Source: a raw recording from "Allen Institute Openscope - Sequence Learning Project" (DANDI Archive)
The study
Head-fixed mice passively watch three 2 s natural movie clips (A, B, C) while two-photon microscopy images four visual cortical areas at two depths each. Random-order sessions come before and after training on the fixed sequence A-B-C. The study asks whether cortical neurons come to predict a learned sequence, and whether this is common to several areas.

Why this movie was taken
One of many recordings in the collection, an unselected excerpt 61 min into a random-order session after 4 training sessions. Awake female mouse, 168 days, Cux2-CreERT2;Camk2a-tTA;Ai93; primary visual cortex (V1), 175 µm deep. GCaMP6f in upper-layer excitatory neurons brightens when a cell fires. Left: fluorescence. Right: same field, dF/F against each pixel's median in this clip, 0% black to +40% white; flickering speckle is noise. Single plane, 4 raw frames averaged, about 0.37 s per frame, 59.58 s; 1.19 µm per pixel. Motion-corrected by the authors, smoothed. Running speed 0 throughout. Onsets (s): A 0.8, 8.8, 20.8, 24.8, 30.8, 32.8, 40.8, 46.8, 54.8; B 2.8, 4.8, 18.8, 28.8, 36.8, 38.8, 44.8, 48.8, 50.8; C 10.8, 26.8, 56.8, 58.8; grey screen -1.2, 6.8, 12.8, 14.8, 16.8, 22.8, 34.8, 42.8, 52.8.

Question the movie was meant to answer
Which cells, if any, change in brightness, when, and is there any consistent relation to a given clip or grey screen?

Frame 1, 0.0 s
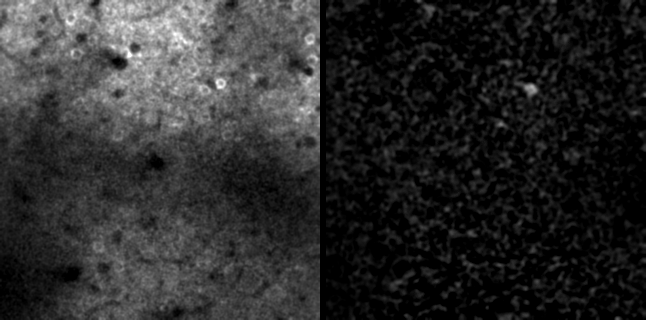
Layer 2/3 of V1 is resting between movie clips here: the screen has been grey for about 1.2 s and clip A starts in 0.8 s. The labelled cells are Cux2-lineage excitatory pyramidal neurons. Their somata appear as rings because GCaMP6f fills the cytoplasm but is largely kept out of the nucleus, and the glow between them is neuropil, the mesh of dendrites and axons. Round dark holes are probably vessels cut across or unlabelled cells, and the broad dim band is probably the shadow of a surface vessel, so weak signals there are harder to detect.

When a neuron spikes, calcium enters through voltage-gated channels and GCaMP6f brightens within a few tenths of a second, then fades more slowly. Upper-layer firing is typically sparse, with each cell driven by particular features in its receptive field. With clips in random order, this session can show clip preference, and comparison with pre-training sessions can test for learned prediction.

At present one soma is clearly above its median, a modest ring beside the brightest ring-shaped cell, which itself is not raised: resting brightness is not activity. A fainter patch nearby is less certain. This activity during grey could be spontaneous or residual calcium from an earlier stimulus.

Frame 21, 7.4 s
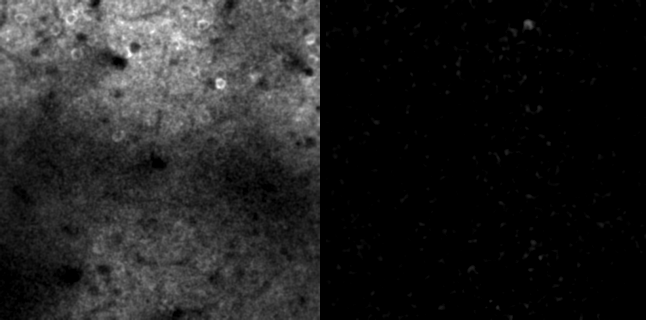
Clip A drives a few neurons hard and briefly, the sparse firing expected of layer 2/3. At 1.1 s, about 0.3 s into A, a soma at the edge of the shadow band and a disc-like soma far below it are both strongly raised; the disc cell had already begun to rise in the frame spanning A's onset. A third soma, near an upper corner, is as bright but was already raised during grey at 0.4 s, so A did not start its firing. A soma inside the shadow band joins at 1.5 s. Late in A another cell far below is strongly raised and a close neighbour of the edge cell weakly so, probably because different moments of the clip suit different receptive fields.

During the first B, the brightest ring-shaped cell rises modestly, with a fainter ring elsewhere. As B repeats the population is nearly quiet, but from about 1.2 s a scattered group is raised, including a small bright body with a thin process, probably a dendrite carrying calcium. A soma at the top edge brightens only near the end of both Bs.

In grey, only one weak soma near the top remains. The diffuse glow also falls below its median, which could mean less neuropil input or a slight focus shift. Clip preference needs matched repeats.

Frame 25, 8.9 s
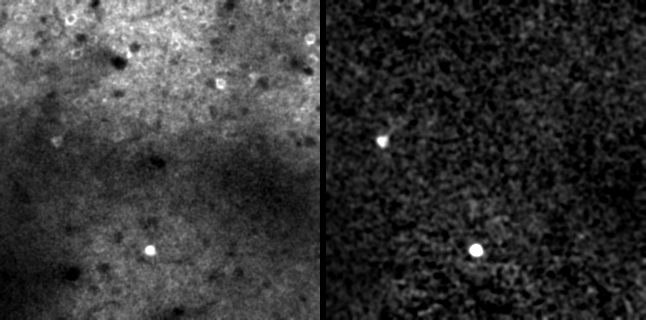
Layer 2/3 passes from weak activity in grey to a sharp, sparse burst as clip A returns. One soma near the top brightens modestly at mid-grey, then fades, with only faint, brief signals from two cells far below. Because the screen was unchanging, this firing is probably spontaneous.

At 8.9 s two other somata jump from baseline to strongly raised in one frame: one at the edge of the shadow band with a short process, probably a dendrite, and one below it as a solid disc, the stronger of the two. The abrupt rise suggests a burst of spikes. A began at 8.8 s, and the frame covers about 0.1 to 0.5 s of the clip, so a fast visual response fits. By position these are the two somata that answered the first A at 1.1 s, so coincidence is already less likely, although two trials are few. The soma near the upper corner, bright around the first A, stays silent this time.

The diffuse glow had already been recovering during grey, and it peaks in this same frame, about 4% above its median, which fits neuropil joining the response to A's onset.

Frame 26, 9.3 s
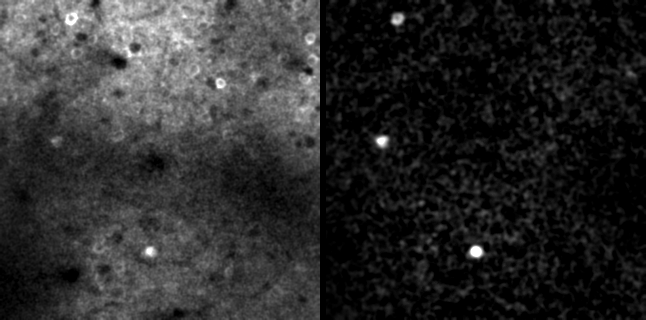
Two neurons hold their response about half a second into clip A, and a third joins a frame later, so the layer 2/3 cells are recruited in a staggered way. The newcomer, a ring-shaped soma near the top that is already bright at rest, rises moderately. It could prefer a slightly later feature of A or receive slower recurrent input, although one trial cannot separate these from spontaneous firing; it was not raised at this phase of the first A.

The solid disc-like cell stays above the dF/F ceiling, but its fluorescence is already dimmer, which suggests its spike burst has ended or slowed and calcium is being cleared. The cell at the shadow's edge holds its level, while the faint process beside it is no longer distinct.

The diffuse glow drops back from its onset peak although A is playing. Neuropil in mouse V1 is itself visually driven (PMC5519560), so it may have answered A's onset and then fallen; a slight focus shift is the alternative. As the neuropil dims, faint somatic rings stand out better among the lower cells. The disc cell's fading remains after its local surround is accounted for.

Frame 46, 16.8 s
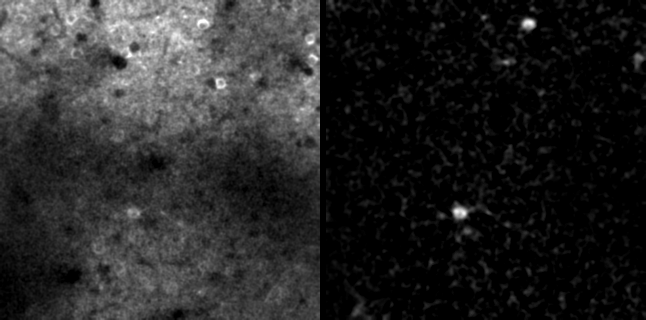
Activity passes from one small set of layer 2/3 neurons to another, with the strongest firing at the very end of clip C and then in grey. Late in A the early responders are back at baseline and three other somata are modestly raised, the clearest at the side of the field beyond the shadow. The population is then almost silent midway through C.

At 12.3 s, 1.5 s into C, one of two neighbouring somata flanking the earlier ring-shaped responder begins to rise. It flares by 12.7 s, as C ends, and its partner follows at 13.0 s. A start within C favours drive by the clip's last moments over an offset response to grey, though spontaneous bursting is not excluded. Fine processes light up near the shadow band, probably dendrites. The side cell is raised again at 12.7 s, so its firing is not exclusive to A.

The pair is quiet by 14.2 s, while the soma near the top that was active in the previous grey flares at 13.8 s, fades, and brightens again at 16.4 to 16.8 s. GCaMP6f decay alone would not rebound, so this cell probably fired repeatedly. A soma at the side fires at 16.4 s, and a lower soma with a thin process joins at 16.8 s, probably spontaneously.

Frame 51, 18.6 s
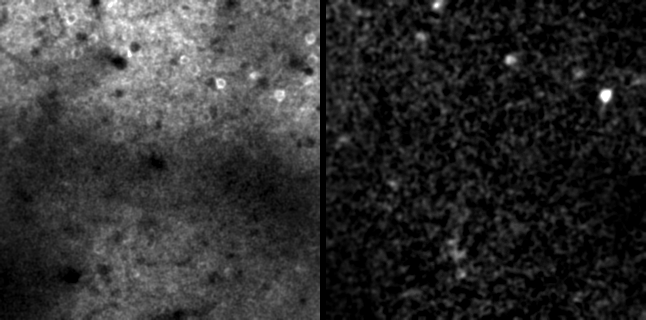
Layer 2/3 keeps producing strong, sparse bursts without a movie: the screen has been grey since 12.8 s, so this firing is probably spontaneous. By 17.1 s, the soma near the top and the lower soma with a process have both faded steeply, while two other upper somata jump to very high dF/F within one frame. Fine streaks near them are probably calcium-filled neurites. Their joint onset could reflect shared recurrent input or a brief change in cortical state, although coincidence is possible.

That pair dims over about a second, with little left by 18.2 s, as expected when spiking stops and calcium is cleared. A third soma, only faintly raised before, stays elevated through 18.6 s, which suggests continued firing.

At 18.6 s another neuron flares abruptly, with a short process below it. The frame runs past B's onset at 18.8 s, but leaves under 0.2 s for a visual response to arrive and for GCaMP6f to rise this far, so a response to B is unlikely. Bursts this deep into grey show that strong firing needs no clip.

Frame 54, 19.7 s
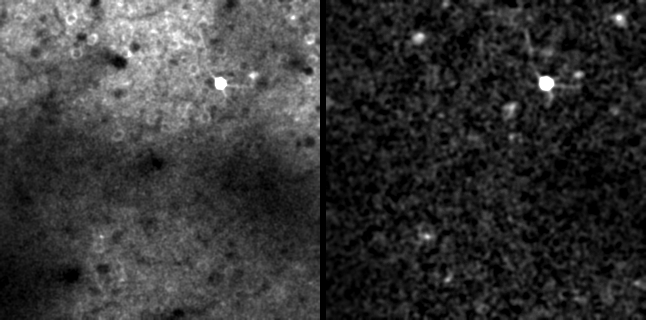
Layer 2/3 is nearly quiet as clip B begins, then one neuron fires extremely hard about 0.9 s into it. The cell that flared just before B is almost at baseline by 19.0 s, so its burst was brief. The diffuse glow stays slightly above its median through this fading and then rises with the new activity, so the cell's decline is its own.

By 19.7 s, a resting-bright ring-shaped cell, the one that rose modestly at the same phase of the first B, jumps from no visible rise to a saturated disc in one frame. Thin processes radiate from it, probably dendrites filled with calcium by back-propagating action potentials. A line farther up may be another stretch of the same arbor. Several scattered somata rise moderately alongside it.

A mid-clip feature of B could drive this cell, which has now risen about 0.9 s into two of three Bs, but it was silent at this point of the second B. With strong bursts also occurring in grey, a preference for B remains unproven.

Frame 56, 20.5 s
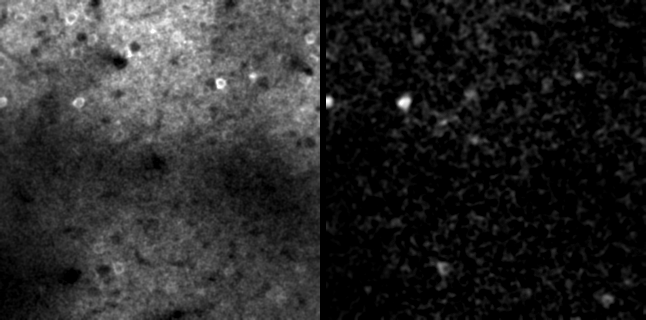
Late in clip B, firing passes rapidly between layer 2/3 neurons instead of building in one group. The cell that saturated at 19.7 s is only moderately raised by 20.1 s, with its processes gone, and close to baseline by 20.5 s. Its burst was therefore brief, with calcium cleared within about 0.8 s.

As it fades, an upper soma and a small bright body that were already moderately raised peak at 20.1 s, joined by a soma at the field's edge, which jumps from weakly raised to strongly raised, and a lower one. Most then weaken; the edge-of-field cell stays clearly raised, while another soma just above the shadow band flares at 20.5 s. The staggered peaks could reflect successive features of B.

The lower soma, by position, fired at the same phase of the second B, 1.2 s in; the edge-of-field soma was raised weakly earlier in that clip, and the soma above the shadow band near its end. Repeated drive by late B is therefore likely, at least for these cells. The first B left the lower soma silent, so the response is not obligatory. A starts only at 20.8 s and cannot explain this.

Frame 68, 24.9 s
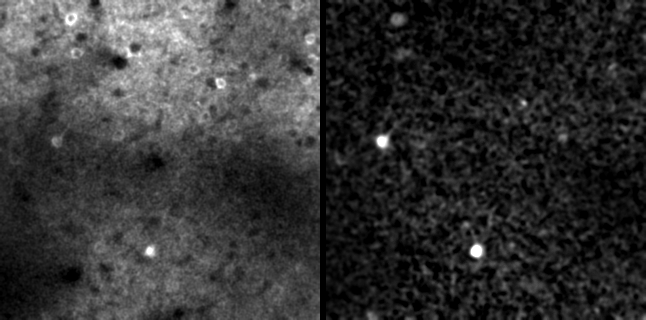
Clip A recruits the same layer 2/3 neurons at two successive onsets, as it did at the first two, the best evidence so far for a clip-locked response. The disc-like cell is already raised at 20.9 s; by 21.2 s, 0.4 s into A, the cell at the shadow's edge matches it, with a weaker cell in the shadow band. At 24.9 s, just after A restarts, the pair flares again, the edge cell with its short process. The pair responds whether grey or B came before, though less strongly after B, and B's onset from grey at 18.8 s left the population nearly quiet, so an early feature of A fits better than a general onset signal.

Later in A, firing moves on: the shadow-band cell and an upper soma peak at 21.6 s, about 0.8 s in, and fade, while a cell at the far side of the shadow climbs to the strongest rise of this clip at 22.3 s, 1.5 s in. The same far-side cell was raised 1.6 s into the previous A, so a later moment of A may drive it. It is still raised at 22.7 s, then grey is almost silent at 23.5 s until another soma fires at 24.2 s, probably spontaneously.

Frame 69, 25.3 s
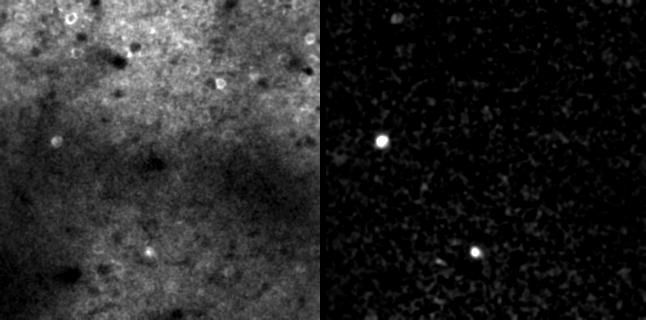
The A-responsive pair keeps its calcium elevated about half a second into the clip, repeating the course seen at 9.3 s. The cell at the shadow's edge is still rising, above the dF/F ceiling, whereas the disc-like cell has already fallen to little more than half its peak. That matching order makes a shared response to early A more convincing. The disc cell probably runs slightly ahead, since at 20.9 s it was strongly raised while the edge cell had barely begun; it starts and ends sooner and need not fire a shorter burst.

The resting-bright ring near the top, slightly raised at 24.9 s, weakens, so no strong third responder joins.

The diffuse glow drops from about 4% above its median to baseline, and faint rings stand out among the lower cells as the neuropil dims. The glow also fell about half a second into A at 9.3 s, and repetition at the same phase fits neuropil driven by the clip better than a chance focus shift. The disc cell's dimming is much larger than this change and reflects calcium clearance.

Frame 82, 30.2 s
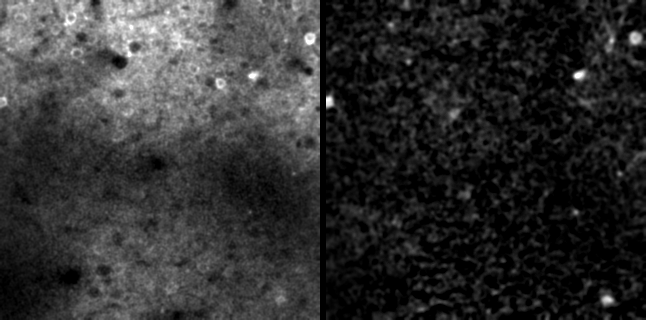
Layer 2/3 repeats its late-B response. At 30.2 s, 1.4 s into B, a scattered group is raised: a soma at the field's edge, a small elongated body, a ring-shaped soma with faint streaks nearby, probably neurites, and a lower soma. By position the edge-of-field soma, the elongated body and the lower soma are the ones that peaked at 20.1 s, 1.3 s into the last B, and the lower soma also fired at this phase of the second B. Their rises far exceed the 2% rise in diffuse glow.

Before that, the A-responsive pair had returned near baseline by 26.1 s, while the far-side cell of the shadow climbed again to 26.4 s, 1.6 s into A, its third late-A rise running. C began almost silently, then recruited several separate somata by 27.6 s. At 28.7 s, just before B, the neighbour of the resting-bright ring near the top saturated, with a short process; its partner on the other side followed at 29.0 s. These are the 13.0 s pair, and both times they fired as C ended, before grey then and before B now. Drive from late C therefore explains them better than an offset response. The first is near baseline by 29.4 s, while a lower soma fires early in B.

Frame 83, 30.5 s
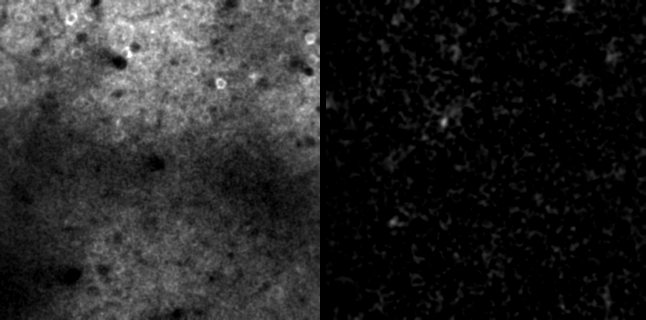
The late-B group falls nearly silent within a single frame, although B still has about 0.3 s to run, so its firing is tied to a brief moment of the clip. The edge-of-field soma, the elongated body, the ring-shaped soma with its streaks and the lower soma all drop from clearly raised to near baseline. A fall of this size in one frame is usual here: the edge-of-field soma dropped from 20.1 to 20.5 s and the disc-like cell after early A by similar steps, as GCaMP6f clears after a short burst. No special explanation is needed.

The diffuse glow also falls slightly below its median, less than 1%, too little to account for the somatic loss. Somata in separate places stopping together fits a shared visual drive that has ended.

Only a few weak spots remain, among them the top-edge soma and the small bright body above the shadow band. Both were raised in the second half of the second B as well, so they may be the next, weaker members of a late-B succession.

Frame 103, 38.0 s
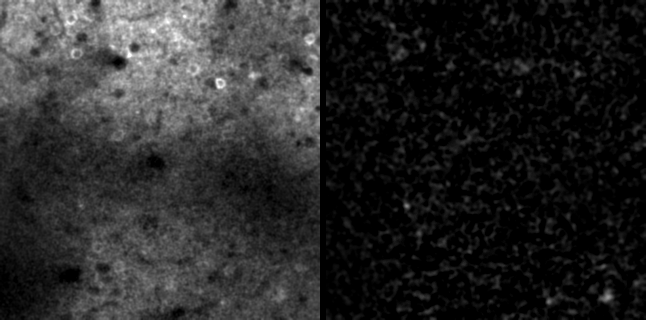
Clip A again drives ordered recruitment of layer 2/3 neurons, now the clearest clip-locked pattern here. At 30.9 s, after B, the disc-like cell rises but the cell at the shadow's edge only faintly. They are at baseline by 31.7 s. When A restarts, the disc cell leads at 32.8 s and both saturate at 33.1 s, then are down by 34.3 s, so they favour an early moment of the clip. Since this A directly followed A, the strong response needs no change of clip.

Later in each A, other cells take over. An upper soma is raised at 31.7 s and again at 33.5 s, with the shadow-band cell modestly beside it, as at 21.6 s. The far-side cell climbs to 32.4 s, 1.6 s into the first A, is still decaying as the second begins, and rises again at 34.3 to 34.6 s. It has now fired late in five consecutive As, strong evidence for a preference for late A.

Grey brings one upper soma's firing at 35.4 s, probably spontaneous. B then begins quietly, apart from a brief rise of the shadow-band cell. At 38.0 s, 1.2 s in, the only clear signal is weak but comes from the late-B lower soma, so it gives that response modest support.

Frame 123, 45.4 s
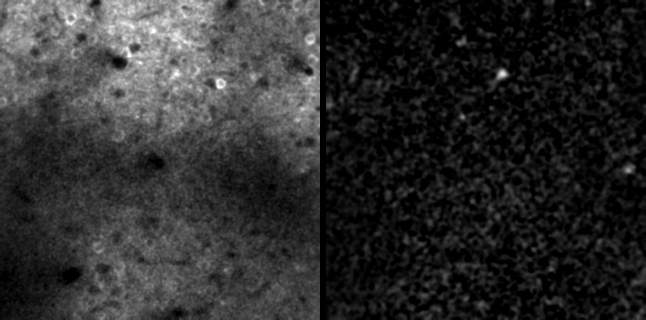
Layer 2/3 again shifts its firing between small groups, with clip A drawing the broadest response. The repeated B begins almost silently at 39.1 s and leaves the late-B lower soma quiet. By 40.6 s, 1.8 s in, the top-edge soma is clearly raised, as near the end of earlier Bs, with other upper somata and a thin process with a bright spot, probably a dendrite, weaker.

When A follows, the disc-like cell rises at 41.0 s to only about a third of its strength at 33.1 s, and the cell at the shadow's edge hardly at all. Their early-A response has now been weaker each time B came before, perhaps because B's last moments leave these cells adapted. At 41.7 s, 0.9 s into A, two upper somata are clearly raised, one of them the usual mid-A cell. The far-side cell starts and peaks at 42.5 s, 1.7 s in, keeping its late-A timing; the small elongated body fires with it, so that body is not exclusive to B. As A gives way to grey, a lower soma is clearly raised.

In grey a close neighbour of the far-side cell saturates at 43.9 s, probably spontaneously. It is fading by 45.4 s, when B is playing and an upper soma fires with a short process, near but distinct from one active in grey.

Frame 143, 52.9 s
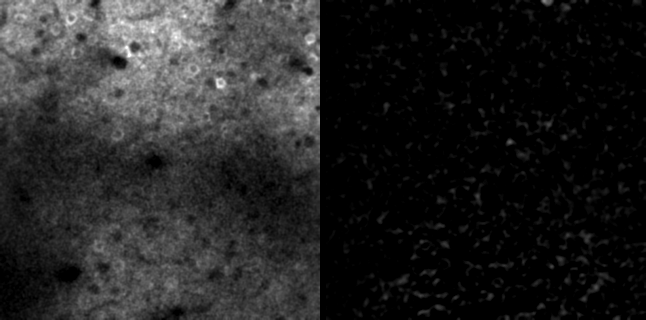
Layer 2/3 repeats its late-B and late-A patterns, with strength varying between trials. The first B ends with the usual lower soma and the soma at the field's edge raised at 46.2 s, 1.4 s in, then the top-edge soma and a different lower cell at 46.6 s.

A follows B, and again the early pair answers weakly at 46.9 to 47.3 s. The mid-A upper soma and, faintly, the shadow-band cell come next. The population is nearly silent at 48.0 s, but the far-side cell flares strongly at 48.4 s, 1.6 s into A, keeping its timing.

In the next B the edge-of-field soma fires early, at 49.5 s, and stays strongly raised to 50.3 s, which suggests continued firing. By then the lower soma and a ring-shaped soma just above the shadow band are raised too. The edge-of-field soma is back at baseline at 51.0 s and fires afresh from 51.4 s, 0.6 s into the repeated B. The lower soma follows at 52.1 s, 1.3 s in, and the top-edge soma at 52.5 s. The lower soma's response has now appeared at this phase in seven of nine Bs, so late-B drive is well supported. As grey begins at 52.9 s, only weak signals near the top edge remain.

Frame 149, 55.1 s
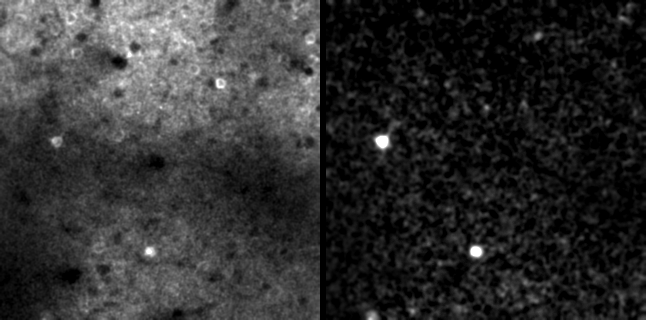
Clip A once more switches on the same two layer 2/3 neurons. The cell at the shadow's edge and the disc-like cell below it show no rise at 54.7 s, in the frame that spans A's onset, then both exceed the dF/F ceiling at 55.1 s, 0.3 s into it. The edge cell again shows a faint short process, probably a dendrite. This response is strong again now that grey precedes A; only the four As that followed B drew weak ones. The pair has answered early A after grey, B or A itself, without a visible anticipatory rise, which favours a visual feature of the clip over prediction of a sequence. A third soma at the lower border is moderately raised, but I cannot tell whether it is a regular member.

During the preceding grey, an upper soma builds from 53.2 s to a peak near 54.0 s, joined abruptly by another at the shadow's opposite side. Both largely fade before A. By position the upper soma is the one active in grey at 7 to 8 s and at 13.8 to 16.8 s, and it has not fired clearly in any clip, so a grey screen may favour it, although other grey periods left it weak or silent. The other cell probably fired spontaneously.

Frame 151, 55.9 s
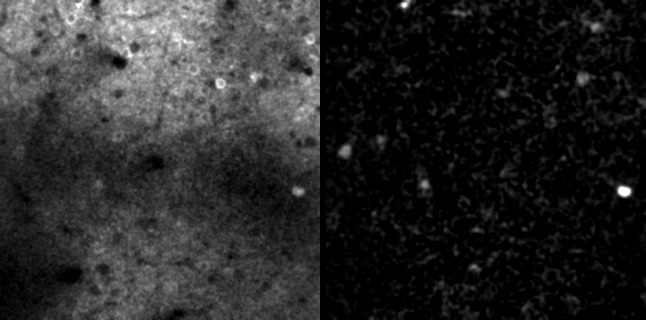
Clip A's early response ends quickly, and firing moves on to other layer 2/3 neurons in a familiar order. By 55.5 s, 0.7 s into A, the disc-like cell has fallen from saturated to almost baseline, while the cell at the shadow's edge is dimmer but still clearly raised, then faint at 55.9 s. The disc cell also faded first at 9.3 and 25.3 s. Since it tends to start about 0.1 s earlier as well, it probably follows a slightly earlier moment of the clip.

As they fade, the shadow-band soma saturates and the mid-A upper soma rises strongly, the same two that peaked together at 21.6 s, so a moment 0.7 to 0.8 s into A probably drives both, although either can fail. They are much weaker by 55.9 s, when the cell at the shadow's far side saturates within one frame and a few somata elsewhere rise modestly. This far-side cell has fired in the second half of A on every clear repeat since 8.8 s, usually peaking about 1.6 s in, so the flare is probably its late-A response beginning a little early. Such succession, early pair, then mid-A cells, then the far-side cell, fits neurons following the changing features of A.

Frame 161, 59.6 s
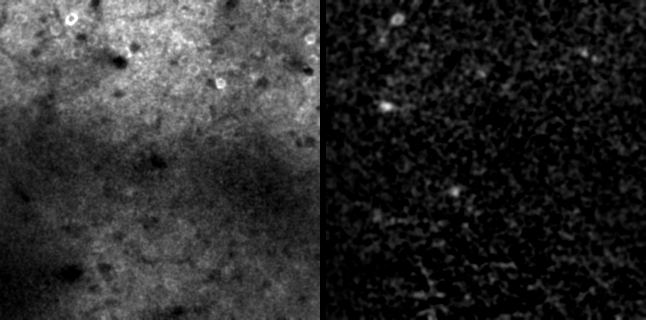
Layer 2/3 repeats its response to the end of clip C. Late in A, the far-side cell stays high, its usual late-A timing, and a ring-shaped soma near the top flares; both are largely down by 57.0 s, as C starts. At 57.3 s, 0.5 s into C, two upper somata are raised, one of them just above the shadow; the same two rose together at 27.6 s, 0.8 s into the previous C. Mid-C is then nearly silent. At 58.1 to 58.5 s the brightest ring-shaped cell rises modestly.

At 58.8 s, two upper somata flanking a resting-bright ring jump strongly within one frame. By position they are the pair of 13.0 and 28.7 s, and they have now fired at the end of all three completed Cs. The next C is only starting, too soon to explain them. Since C was followed by grey, B and now C, drive by the last moments of C fits better than an offset response or the incoming stimulus.

By 59.6 s the pair has faded and the ring between them is modestly raised. The soma above the shadow is up again, 0.8 s into C, as in the last C and at 27.6 s. Late C rests on only three trials, but all three agree.

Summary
Upper-layer V1 pyramidal neurons encode clips sparsely: when a cell spikes, calcium enters and GCaMP6f brightens, then fades as spiking stops and calcium is cleared. Most cells stayed near baseline, though in this mouse line population imaging misses most single spikes (PMC8060029), so dark cells need not be silent. Small groups took turns, and several kept their place in a clip. In A, a disc-like cell and one at the shadow's edge rose first. A shadow-band cell and an upper soma often followed at 0.7 to 0.9 s, and a far-side cell usually peaked about 1.6 s in. In B, a lower soma rose at 1.2 to 1.5 s and a top-edge soma in the last half second. Two neighbouring upper somata flared as C ended. The diffuse glow also rose and fell at fixed phases of the clips, probably neuropil input following the movie, as neuropil in V1 does for gratings (PMC5519560). Strong bursts also arose during unchanging grey, as at 17.1 and 43.9 s, so one flare during a clip proves little.

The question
The movie answers this for a minority of cells. Early A: the disc cell rose at all nine onsets and its edge partner clearly at seven. Late A: the far-side cell rose on eight of nine (about 30 to 95%; 9% on the first), with one rise outside A, late in C. Late B: the lower soma answered seven of nine, the top-edge soma six clearly and three weakly. End of C: the upper pair fired in all three completed Cs, whether grey, B or C came next. One upper soma was clearly active only in grey, but not in every grey period. These relations are far beyond what shuffling the stimulus order gives, yet response size varied and cells sometimes failed. No early-A cell rose visibly before A. None of the nine As followed C and no C followed B, so this excerpt cannot test learned prediction.

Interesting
1. The early-A pair was weaker in all four As that followed B (disc 20 to 36%, edge 5 to 35%) than in the five that followed grey or A (52 to 82% and 45 to 80%). The far-side cell was not weaker after B, so a general loss of gain or focus is unlikely. Adaptation to B's last frames is my guess; V1 populations do adapt to recent stimulus statistics (PMC10724159). The comparison was noticed afterwards and is small. The disc cell also tends to lead its partner by about 0.1 s. Every clip pair repeated many times, imaged faster, would test both.

2. Two upper somata flared together at 17.1 s, more than 4 s into grey. Shared recurrent input or a brief cortical-state change could link them, but coincidence is possible and my confidence is low. Correlations across long grey periods, with pupil tracking and shuffled controls, would test this.

3. A resting-bright ring cell saturated at 19.7 s with thin processes radiating from it, probably dendrites invaded by back-propagating spikes. Strong bursts might thus reach the arbor and influence plasticity. The processes are fairly clear, but the mechanism is inferred. Faster imaging of soma and dendrites with sparse labelling would show which leads.

